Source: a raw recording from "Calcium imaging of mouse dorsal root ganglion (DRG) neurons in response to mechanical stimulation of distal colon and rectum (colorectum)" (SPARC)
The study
The authors keep ganglia (T12 to S1) connected to the colorectum ex vivo in Krebs solution at 32–34°C, stimulate the colorectum mechanically and then chemically, and image sensory neurons to characterise colorectal afferents and locate them in the ganglia.

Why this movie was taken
It is one of many recordings collected across ganglia, mice and stimuli, not chosen for its content. It shows the T12 DRG of a 20.1-week female from the zymosan group. VGLUT2 sensory neurons express GCaMP6f (brighter when calcium rises); only a small share of a ganglion's neurons serve the colon. The stimulus, read from the file name, is probably graded distension (steps from 15 to 60 mmHg); onset times are not recorded. Top: widefield fluorescence, reduced in size. Bottom: the same field, aligned, showing each spot's rise over baseline relative to its surroundings (black none, white 4%), lightly smoothed in space and time. It hides changes shared by the whole field; focus shifts, movement or debris can light it up, and rings or crescents are probably dust. 175 frames, one in 12 of 2100, cover about 35 s (timing inferred from other recordings), so brief events can be missed. Scale not recorded.

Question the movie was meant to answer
Do any neurons in this ganglion change their calcium signal during the recording, and if so, where and when?

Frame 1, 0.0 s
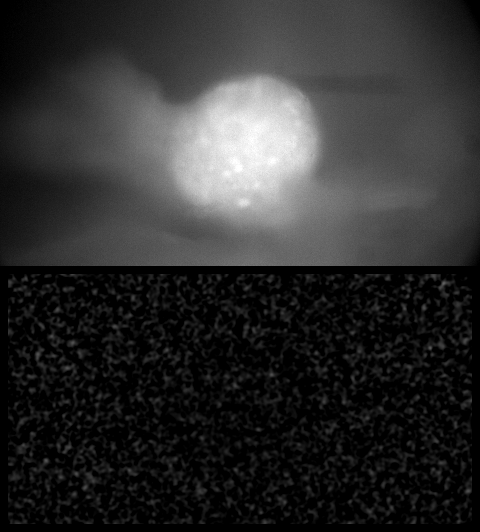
The T12 ganglion holds the cell bodies of sensory neurons, each with a single axon that splits into one branch to the periphery and one to the spinal cord. A small minority of these neurons end in the colorectum. When distension stretches the gut wall, mechanically gated channels depolarise those endings, and spikes travel along the axon. Spikes that invade the soma open voltage-gated calcium channels, and GCaMP6f brightens within a fraction of a second, then fades over roughly a second as calcium is cleared. Graded pressure should therefore probe which neurons respond and at what threshold, in an animal from the zymosan group, where afferents may be sensitised.

At this moment no neuron shows a detectable calcium rise: the rise map holds only fine speckle, similar over the ganglion and the surrounding tissue. The ganglion glows as a rounded mass of packed, mostly blurred somata, with dimmer tissue, probably nerve or root, leaving it on either side. A few somata clustered toward one margin stand out brighter. That brightness could reflect more GCaMP6f, higher resting calcium, better focus or autofluorescence, so it does not by itself mean they are firing. Only a change over time will identify responders.

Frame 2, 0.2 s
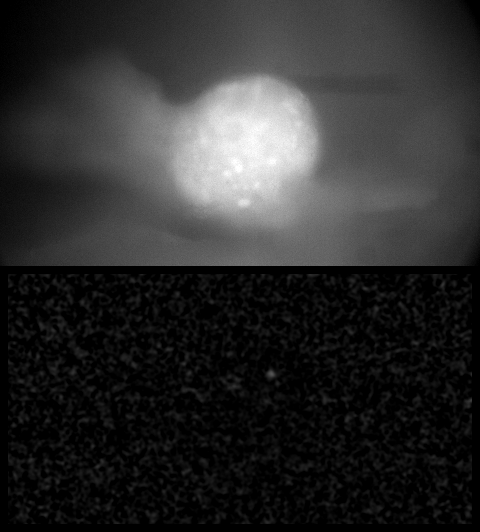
One neuron may be starting to raise its calcium, while the rest of the ganglion stays at baseline. A faint, roughly soma-sized spot now stands just above the speckle inside the ganglion, on the side away from the brighter somata. None of those brighter cells shows a clear rise, which fits the earlier caution that resting brightness does not mark firing.

If the spot is real, a spike or a few spikes have probably invaded this soma and let calcium in through voltage-gated channels. A rise of only 1–2% would suit weak firing, or a cell whose signal is diluted by out-of-focus light from its neighbours. A slight focus shift or noise could look the same, so it remains a candidate until it grows or persists. With no stimulus onset recorded, it could be spontaneous as easily as evoked by distension. The dimmer speckle elsewhere, also outside the ganglion, is lower noise and not neurons falling quiet.

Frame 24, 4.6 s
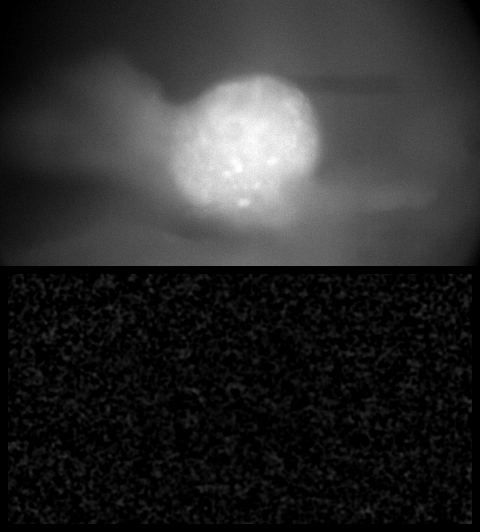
The candidate neuron holds its calcium up for about two seconds and then returns to baseline, which makes real firing more likely than noise. The soma-sized spot stays in one place at a little over 1% through 2.2 s, with two slight humps, and falls away between 2.4 and about 3 s. In DRG somata carrying the slower GCaMP6s, the signal from a single spike decays with a time constant of about 0.7 s (PMC5898788), so this plateau suggests repeated spikes over one to two seconds, after which pumps, exchangers and mitochondria remove the calcium. The ganglion neither moves nor loses focus measurably in this time, so a local focus change is an unlikely explanation.

No other neuron joins it convincingly, and the brighter somata stay at baseline. A small spot at the ganglion's edge stands barely above the speckle at 3.2–3.4 s, too weak to count. Faint patches along the adjoining nerve or root come and go where the tissue is dim, so noise or slight movement explains them better than axonal calcium. By 4.6 s the ganglion is quiet, with nothing yet to tie that one transient to distension.

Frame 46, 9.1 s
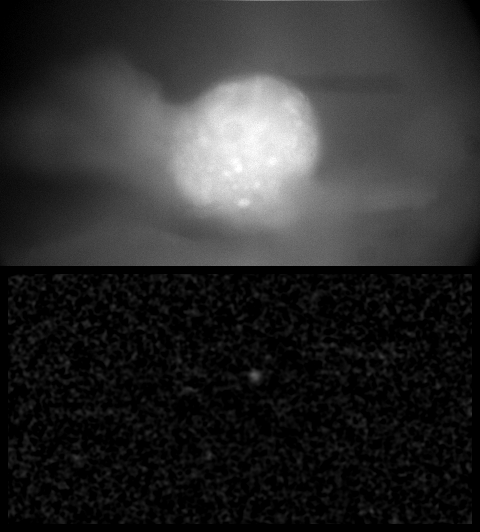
Three neurons now raise their calcium in turn, after a quiet spell that lasted until about 6 s. A cell just inside the margin, on the same side as the brighter somata, rises first and slowly: barely above the speckle from 6.2 s, strongest near 7.8–8.2 s and almost gone by 9.1 s. A small cell at the opposite edge brightens by 7.4 s, peaks at about 1.6% at 7.8 s and fades by about 8.9 s. A third soma, deeper in the half away from the brighter cells, starts at 8.0 s and is the clearest now. It lies beside the neuron that fired at the start, more than two soma widths away, so it is a neighbour and not the same cell.

Each probably fired a short train of spikes, with calcium entering the soma and then being cleared. The ganglion jolts slightly for under half a second near 7.7 s, but the edge signal begins before it and outlasts it. A cell at this place also brightens and fades in two other recordings of this ganglion, so a small neuron is the better reading. Rising gut pressure could recruit afferents one by one as thresholds are crossed, but spontaneous firing fits equally well without a known onset. The brighter somata still show no rise.

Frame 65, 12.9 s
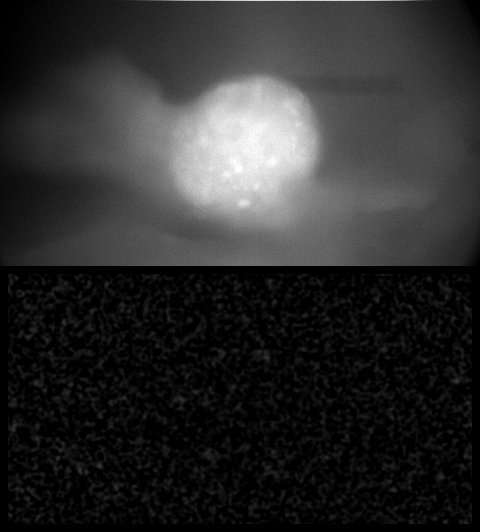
The deeper neuron ends its calcium transient and the ganglion returns to baseline. Its soma stays raised through 10.3 s, is barely above the speckle by 10.9 s and cannot be seen by 11.7 s. Counting from its start near 8.0 s, the signal lasted between two and three seconds. It held for most of that time and then fell within about a second, so the cell probably kept firing for a second or two before pumps and exchangers cleared the calcium. A single spike would be expected to fade sooner. The neuron just inside the margin, already fading, drops out by about 10.3 s.

No other soma clearly takes over. A faint patch at the ganglion's edge, where the nerve or root joins, is no stronger than the flicker. The ganglion begins a very small displacement near 10 s, about 0.2% of its width, and holds it through 12.9 s. If a pressure step pulls on it through the nerves, the deep neuron started before that step and fell silent during it. A slowly adapting afferent would instead be expected to keep firing through steady distension. Spontaneous bursts, or input unrelated to pressure, fit this neuron better, though the cause of the movement is a guess.

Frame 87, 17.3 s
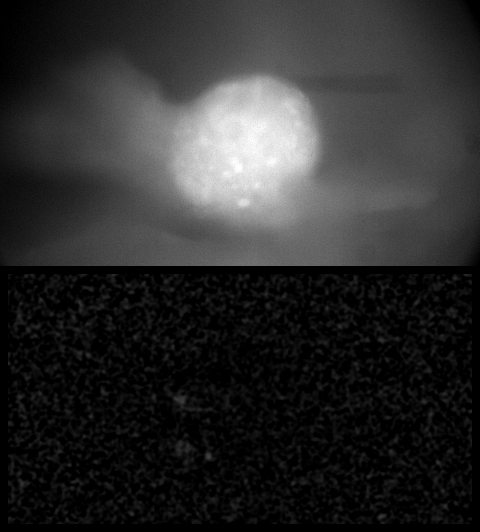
One neuron at the edge of the ganglion, where the nerve or root joins, now holds its calcium up longer than any cell so far. It rises over about half a second from 13.1 s, stays near its peak of 1.3% until 14.7 s, then weakens slowly but remains visible at 17.3 s, more than four seconds on. Calcium from one short burst would probably have cleared sooner, so continued, slowing spikes are likely. Movement explains it poorly: the ganglion's small displacement began near 10 s and reverses at about 14.1 s, while this compact spot stays in place. The faint streak beside it appears only after about 16 s, when the ganglion moves again.

A cell near the margin, on the side of the brighter somata, behaves differently: it rises from 13.3 s, is gone by about 14.2 s and returns just as strongly at 14.7–14.9 s, suggesting two brief bursts. It lies far along the margin from the cell that rose near 8 s, so it is another neuron. That earlier cell, just inside the margin, rises again: a trace at 15.9 s becomes clear by 17.3 s, beside a diffuse patch I would not yet call a cell. Activity is again scattered and weak. Neither the first of these onsets nor the second burst coincides with a start of movement.

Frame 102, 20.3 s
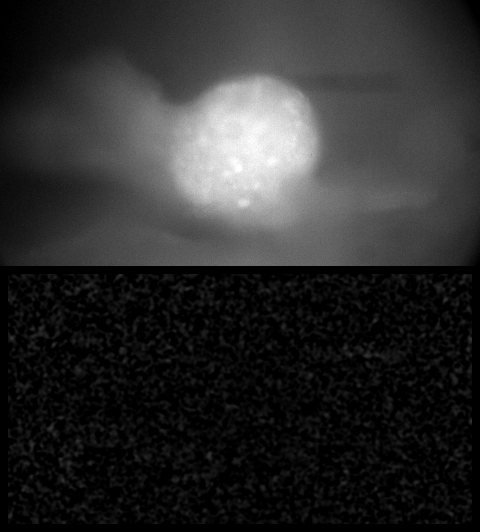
The small neuron just inside the ganglion's margin, which also fired near 8 s, keeps its calcium raised after its neighbours fade. Its compact spot is strongest near 17.7 s, persists more weakly through 18.9 s and is barely above the speckle by 20.3 s. Counting from its first faint trace at 15.9 s, the calcium signal lasted about four seconds, with a gradual rise and a slow, uneven fall. Continued low-rate firing that then slowed would explain this better than one abrupt burst, because each spike adds calcium before the last has been cleared.

The neuron where the nerve or root joins fades in place between about 17.9 and 18.5 s, some five seconds after it began. The ganglion holds a steady displacement of about 0.4% of its width throughout this interval, so both declines happen without a movement to cause them. The faint streak around the fading spot is probably the rim of a dust ring, because matching rims appear elsewhere with the displacement. The diffuse patch along the same margin dissolves by about 19.3 s. It is broader than a soma in focus and could be a deeper neuron or local tissue shift.

No new neuron clearly joins, so the ganglion returns almost to baseline.

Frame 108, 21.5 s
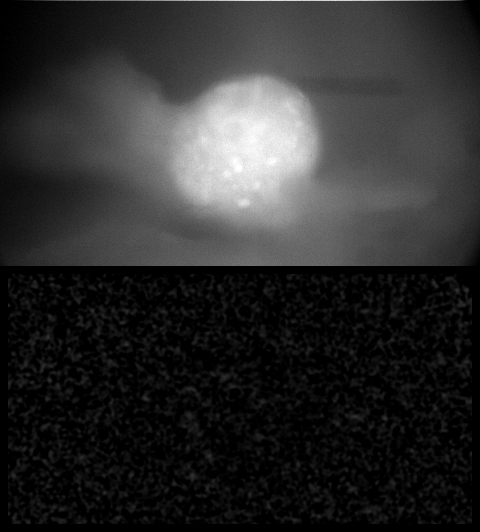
No neuron can be credited with a new calcium transient here; instead the ganglion slips back to its resting position at about 20.7 s. It had been displaced by about 0.4% of its width since 16.1 s, some four and a half seconds. Two weak patches appear by 21.1 s, one diffuse and just inside the margin on the side where the nerve or root joins, and a smaller one further along the edge. Both are clearest at 21.3 s and nearly gone by 21.5 s. A third patch comes and goes with them well outside the ganglion, where there are no somata. Such synchrony, just after the slip, fits tissue movement better than separate neurons firing.

A pressure step in the gut, pulling on the attached nerves, is a likely cause of the displacement. Earlier work with a similar preparation used steps of 5 s at 15, 30, 45 and 60 mmHg (PMC6513768). Another distension recording of this ganglion shows four such displacements of growing size, and two shear recordings of it show none. On that reading, the displacements from about 10 to 14.1 s and from 16.1 to 20.7 s were the first two steps, and none of the neurons so far started at either onset.

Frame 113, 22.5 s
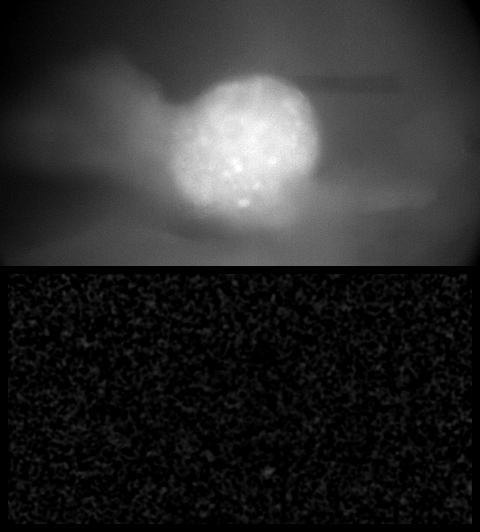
The ganglion moves again from about 22.3 s, further than before, and one spot at its margin, beside the brighter somata, brightens in the same moment. Little stands out there at 22.3 s, but a roughly soma-sized spot is present by 22.5 s, at just under 1%. It lies where a neuron fired two brief bursts near 13–15 s, so the same cell may be firing again as the gut is stretched. A neuron at this place also brightens strongly in a shear recording of this ganglion, which shows that the site holds an excitable cell.

Movement remains a strong rival. The spot sits on the steep brightness border of the ganglion, is about half as strong as the earlier bursts, and appears just as the tissue shifts. A fade over a second or two while the displacement holds would favour the cell.

If this is the third pressure step, no other neuron answers its onset within the first fraction of a second. The brightest soma nearby shows no rise, and the patches of 21.3 s are gone.

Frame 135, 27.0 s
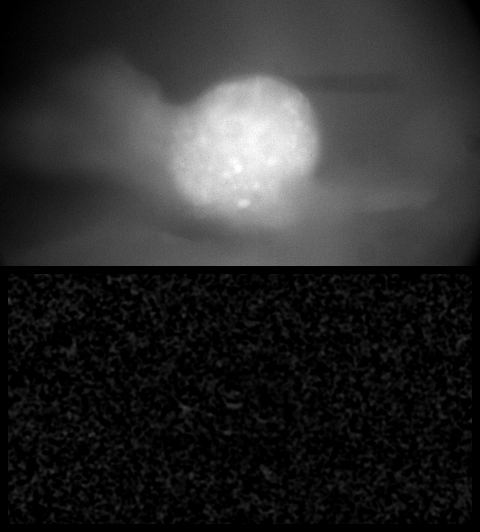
No neuron makes a convincing new calcium transient over these four and a half seconds, although the ganglion stays displaced throughout by about 0.9% of its width. If this is a sustained pressure step, no afferent in view answers it detectably. The marginal neuron's spot from 22.5 s is gone by about 23.1 s, so any burst there was very brief, and the slower fade that would have supported it is missing. A faint, elongated patch returns at about the same place near 26.8 s, but it barely clears the speckle.

The clearest signals are two thin arcs, one just inside the margin where the nerve or root joins and one deeper in the ganglion. They appear faintly by about 22.9 s, are clearest near 24.7–25.6 s and leave traces at 27.0 s. Calcium entering a soma should fill its whole outline. These arcs are rims of rings that also lie outside the ganglion, so they are dust on the optics showing up because the tissue has moved past it. The arc near the nerve or root lies beside, not on, the spot that was raised from 13.1 to about 18 s, so it does not weaken the case for that neuron.

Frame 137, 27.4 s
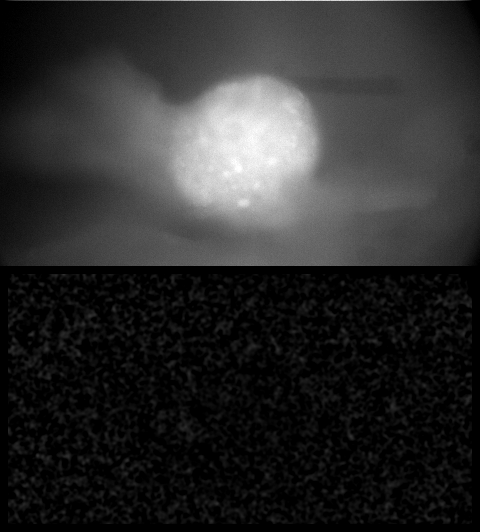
No neuron starts a calcium transient here; the ganglion slips back to its resting position at 27.4 s. It had been displaced for about five seconds, after four and a half seconds the time before, and this displacement was about twice as large. Growing displacements of similar length fit graded pressure steps pulling on the ganglion through the nerves better than irregular gut contractions, although pressure itself was not recorded. The end of the stretch brings no detectable off-response from any neuron in this first moment.

The arcs fade at 27.2 s and are gone at 27.4 s, as expected of dust rims once the tissue lines up with them again. A diffuse patch briefly takes the place of the one near the nerve or root, alongside faint patches in tissue well outside the ganglion, and all are almost back to speckle by 27.4 s. A soma clearing calcium should dim in place over about a second, so this quick change of shape supports movement rather than firing.

The marginal neuron's faint patch from 27.0 s also disappears, so a renewed burst there is not supported.

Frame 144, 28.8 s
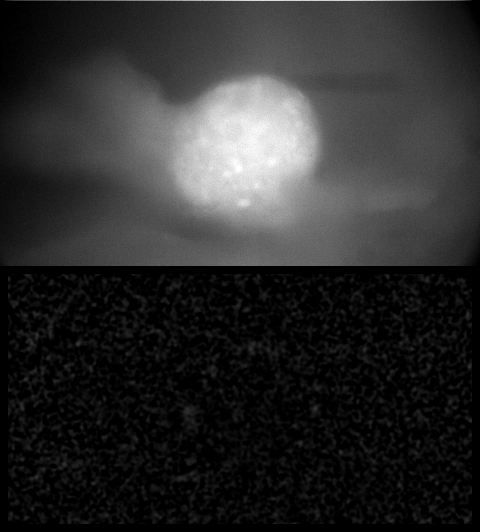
The small neuron at the ganglion's edge, on the side away from the main nerve or root junction, probably fires a short burst here. Its spot is a trace at 27.6 s, clear at 27.8 s, strongest at about 1% near 28.0–28.2 s and falling from 28.4 s, with a faint remnant at 28.8 s. A rise within about half a second and a fade over a similar time suit a soma invaded by one or a few spikes, then clearing the calcium. It lies exactly where a spot rose and faded near 7.8 s, which favours one cell firing twice. It is smaller than the other responders and sits on a steep brightness border, but the tissue is at rest from 27.4 to 28.8 s, so sliding does not explain it.

If the displacements mark pressure steps, this burst falls in the gap between two of them, so steady stretch did not drive it. Release of stretch just before it, or spontaneous firing, could have.

The inner patch near the nerve or root fades and returns diffusely near 28.8 s. Its changing shape argues against a bursting neuron there. The brighter somata stay at baseline.

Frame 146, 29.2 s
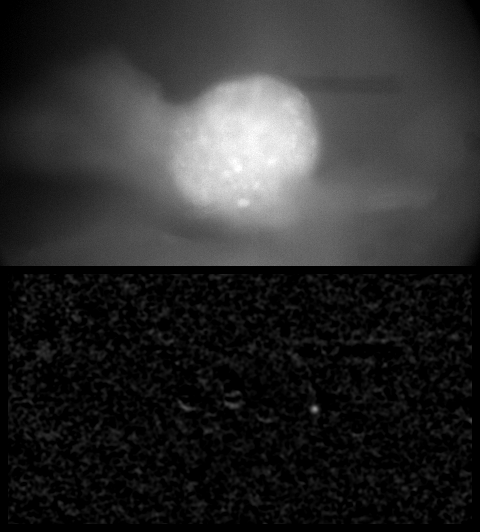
The ganglion is displaced again at 29.0 s, further than at any time before, and the small edge neuron raises its calcium in the same moment. Its spot, nearly gone at 28.8 s, brightens at 29.0 s and is stronger still at 29.2 s, now the brightest signal in the field at about 1.7%. The paired arcs reappear in the same step and the long shadow beside the ganglion gains a bright and dark edge, as expected when tissue moves past dust. The displacement is about 1.6% of the ganglion's width, nearly twice the previous one.

If this is the highest pressure step, the edge neuron is the first cell here whose rise begins with a step, as a stretch-sensitive afferent would. Two things hold back that reading: the same cell fired near 7.8 s and 28 s with the tissue at rest, and movement could add to a small spot on the ganglion's border. Still, the spot keeps growing from 29.0 to 29.2 s while the arcs hardly change, and it is round, not arc-shaped, which favours calcium. A slow fade in place while the displacement holds would settle it further. The brighter somata stay at baseline.

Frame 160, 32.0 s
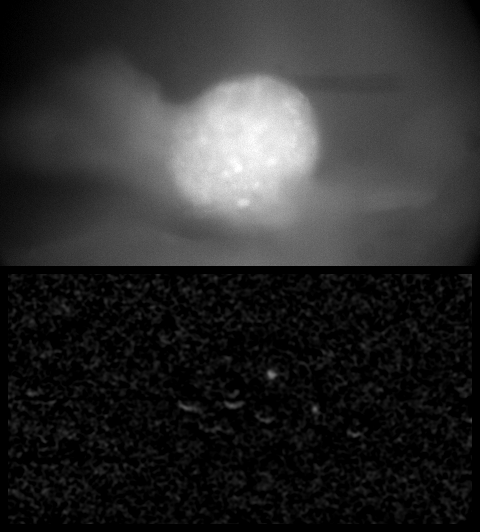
Two neurons now have raised calcium while the ganglion is held displaced: the small edge cell, then a neuron deep in the half away from the brighter somata. The edge cell's signal climbs until about 30.4 s, to roughly 2.3%, stays strong through 31.2 s, then weakens in place to 31.6 s and is faint at 32.0 s. The displacement and the arcs stay constant over that rise and fall, so calcium explains it far better than movement. Spikes that start with the stretch and slow within two to three seconds would suit an adapting afferent, but one such event cannot show that.

The deep neuron is at baseline at 31.0 s, begins to rise at 31.2–31.4 s, and is a filled, soma-sized spot from 31.6 to 32.0 s. A burst of spikes invading the soma is likely. It lies at the place of the neuron that fired in the first two seconds, beside, not at, the one that fired from 8 to 11 s. Its rise comes more than two seconds after the displacement began, so it did not respond to the onset of stretch.

The arcs are rims of dust rings, since similar ones lie outside the ganglion. With pressure unrecorded, the link of either cell to distension stays tentative.

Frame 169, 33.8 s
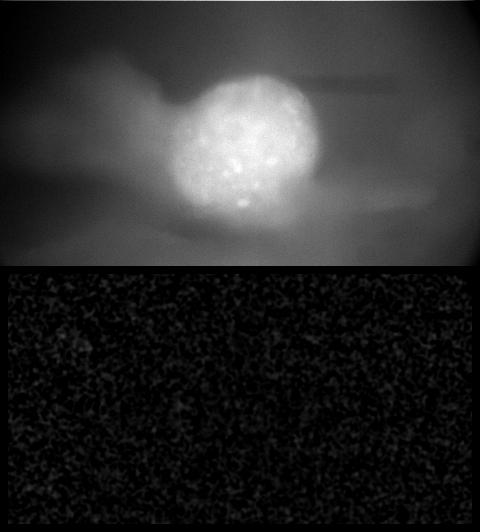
The deep neuron completes its calcium transient, which supports the burst of spikes proposed at 32.0 s. Its filled spot stays strong through 32.2 s, weakens in place by 32.6 s, leaves a trace at 33.0 s and is at the speckle by 33.2 s. That is nearly two seconds from first sighting, with a fade of about a second, as expected if firing stops and pumps and exchangers clear the soma. The small edge neuron also fades to speckle by about 33.0 s, roughly four seconds after its rise began.

Both cells fall silent before the ganglion moves back, which happens between 33.4 and 33.8 s, after nearly five seconds of displacement. The arcs persist until then and vanish together, as dust rims should when the tissue returns. If the displacement marks a pressure step, the edge cell stopped while the stretch was still held, which would suit adaptation, and neither cell gives a detectable response to the release.

The speckle at 33.8 s is about as strong as in most of the recording, so the blank map means that no neuron is active at the usual sensitivity.

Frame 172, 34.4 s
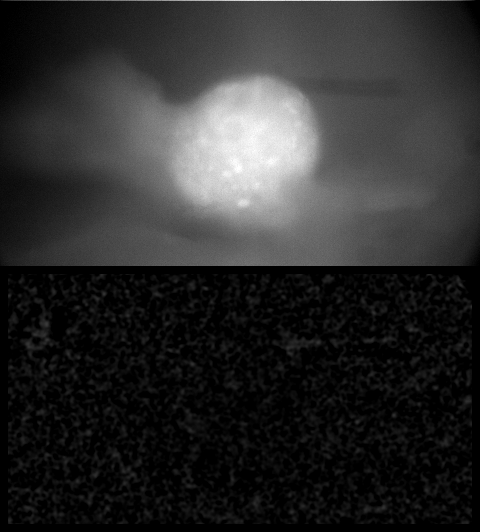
No neuron starts a detectable calcium transient here, and the sites of the deep neuron and the small edge cell stay at baseline. Both had faded by about 33 s, and neither rebounds over the next second or so, which fits firing that has ended and calcium that has been cleared. The ganglion has returned to its resting position, so a release of stretch, if that is what happened, evokes no visible response in any soma.

The signals that do appear are not somata. A faint patch well outside the ganglion drifts away from it between 33.8 and 34.4 s and has a dark partner by the end, as floating debris would; a firing cell would brighten in place. By 34.4 s a streak also lies along the shadow, which has shifted slightly relative to the ganglion, so small movements continue while firing is undetected.

Near the end of the recording, the evidence supports a few weak, scattered, short-lived responders. The most convincing are the small edge cell and two neighbouring deep neurons: one active from 8 to 11 s, the other at the start and again near 31.2–33 s. Only the edge cell's last rise began with a displacement of the ganglion.

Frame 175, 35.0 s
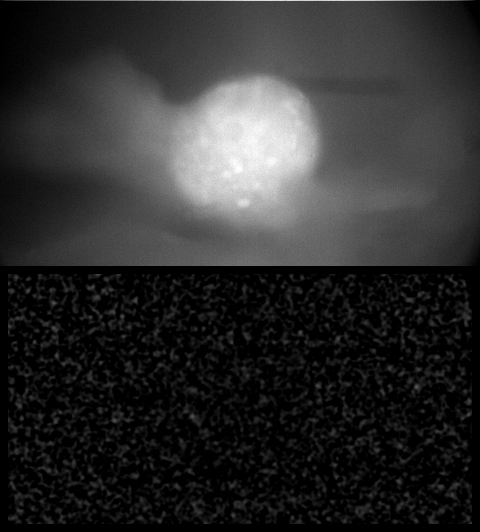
The ganglion ends the recording at baseline, with no neuron starting a convincing calcium transient. The deep neuron and the small edge cell stay silent, so neither resumes firing within about two seconds of clearing its calcium. The streak along the shadow persists at 34.6 s and is gone by 34.8 s, as is the drifting patch outside the ganglion, which fits tissue and debris settling. The stronger speckle at 35.0 s spans the whole field, including areas without somata, so it is noise and not a general rise in activity. A faint point just inside the margin near the nerve or root at 35.0 s is no stronger than the speckle elsewhere in that frame, so I would not count it as a responder.

Overall, a few neurons probably fired briefly and out of step. The ganglion was displaced four times for about four to five seconds, further each time, which probably marks the pressure steps. Most of the firing began before or between those displacements or well after their onsets, so it was probably spontaneous or driven by something else. The edge cell's rise at 29.0 s is the one exception. The movie cannot show whether any of these neurons serve the colon.

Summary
The T12 ganglion holds somata of sensory neurons, a minority of which serve the colorectum. Stretch of the gut wall depolarises their endings; spikes that reach the soma open calcium channels, and GCaMP6f brightens until the calcium is cleared. Here the ganglion was mostly quiet, with a few weak signals of about 1–2%. A deep neuron was raised for the first two seconds. A cell just inside the margin (6.2–9 s), a small edge cell (7.4–8.7 s) and a second deep neuron (8.0–10.9 s) followed. A neuron where the nerve or root joins was raised from 13.1 to about 18 s, a marginal neuron fired twice between 13.3 and 15.1 s, and the inner marginal cell rose again from 15.9 to 20.3 s. The edge cell fired near 28 s and, most strongly, from 29.0 to about 33 s; the first deep neuron returned at 31.2–33 s. The ganglion was displaced four times, further each time, probably by the pressure steps. The arcs seen then were dust. It ended at baseline.

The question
Yes, probably: about six neurons changed their calcium. The best supported are the small edge cell (7.4–8.7, 27.6–28.8 and 29.0–32.8 s) and two neighbouring deep neurons in the half away from the brighter somata, one at 0.2–2.4 and 31.2–33.0 s, the other at 8.0–10.9 s. The inner marginal cell, the bursting marginal neuron and the neuron at the nerve or root junction are somewhat less certain. The patches near 21.3 s and the 22.5 s spot came with movement and do not count. At 0.0, 12.9 and 35.0 s no neuron clearly responds. If the displacements (about 10–14, 16.1–20.7, 22.3–27.2 and 29.0–33.7 s) mark the pressure steps, only the edge cell's rise at 29.0 s starts with one. Nothing shows that these cells serve the colon.

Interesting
1. Several neurons fired more than once, out of step with each other and mostly not at the start of a displacement. The edge cell and the first deep neuron also fire in a shear recording of this ganglion, so much of this may be spontaneous or serve other inputs. Confidence is moderate. Analyse all 2100 frames, repeat with logged pressure and without distension, then block conduction between gut and ganglion.

2. The brightest somata showed no convincing rise. They may express more GCaMP6f, hold high resting calcium, be damaged, or simply not be driven by this stimulus. I am fairly sure of the absence at this sensitivity, but not of the cause. Test with nerve stimulation or high potassium, then a calcium-independent or lifetime measure of resting calcium.

3. The ganglion's displacements grew from about 0.2% to 1.6% of its width and each lasted four to five seconds, close to the 5 s steps from 15 to 60 mmHg used in earlier work (PMC6513768). Another distension recording of this ganglion shows the same four-step pattern and two shear recordings do not. Movement is near certain, and pressure as its cause is likely. If logged pressure confirms this, tissue movement could supply the missing stimulus times, and would show whether the edge cell's response to the largest step repeats.

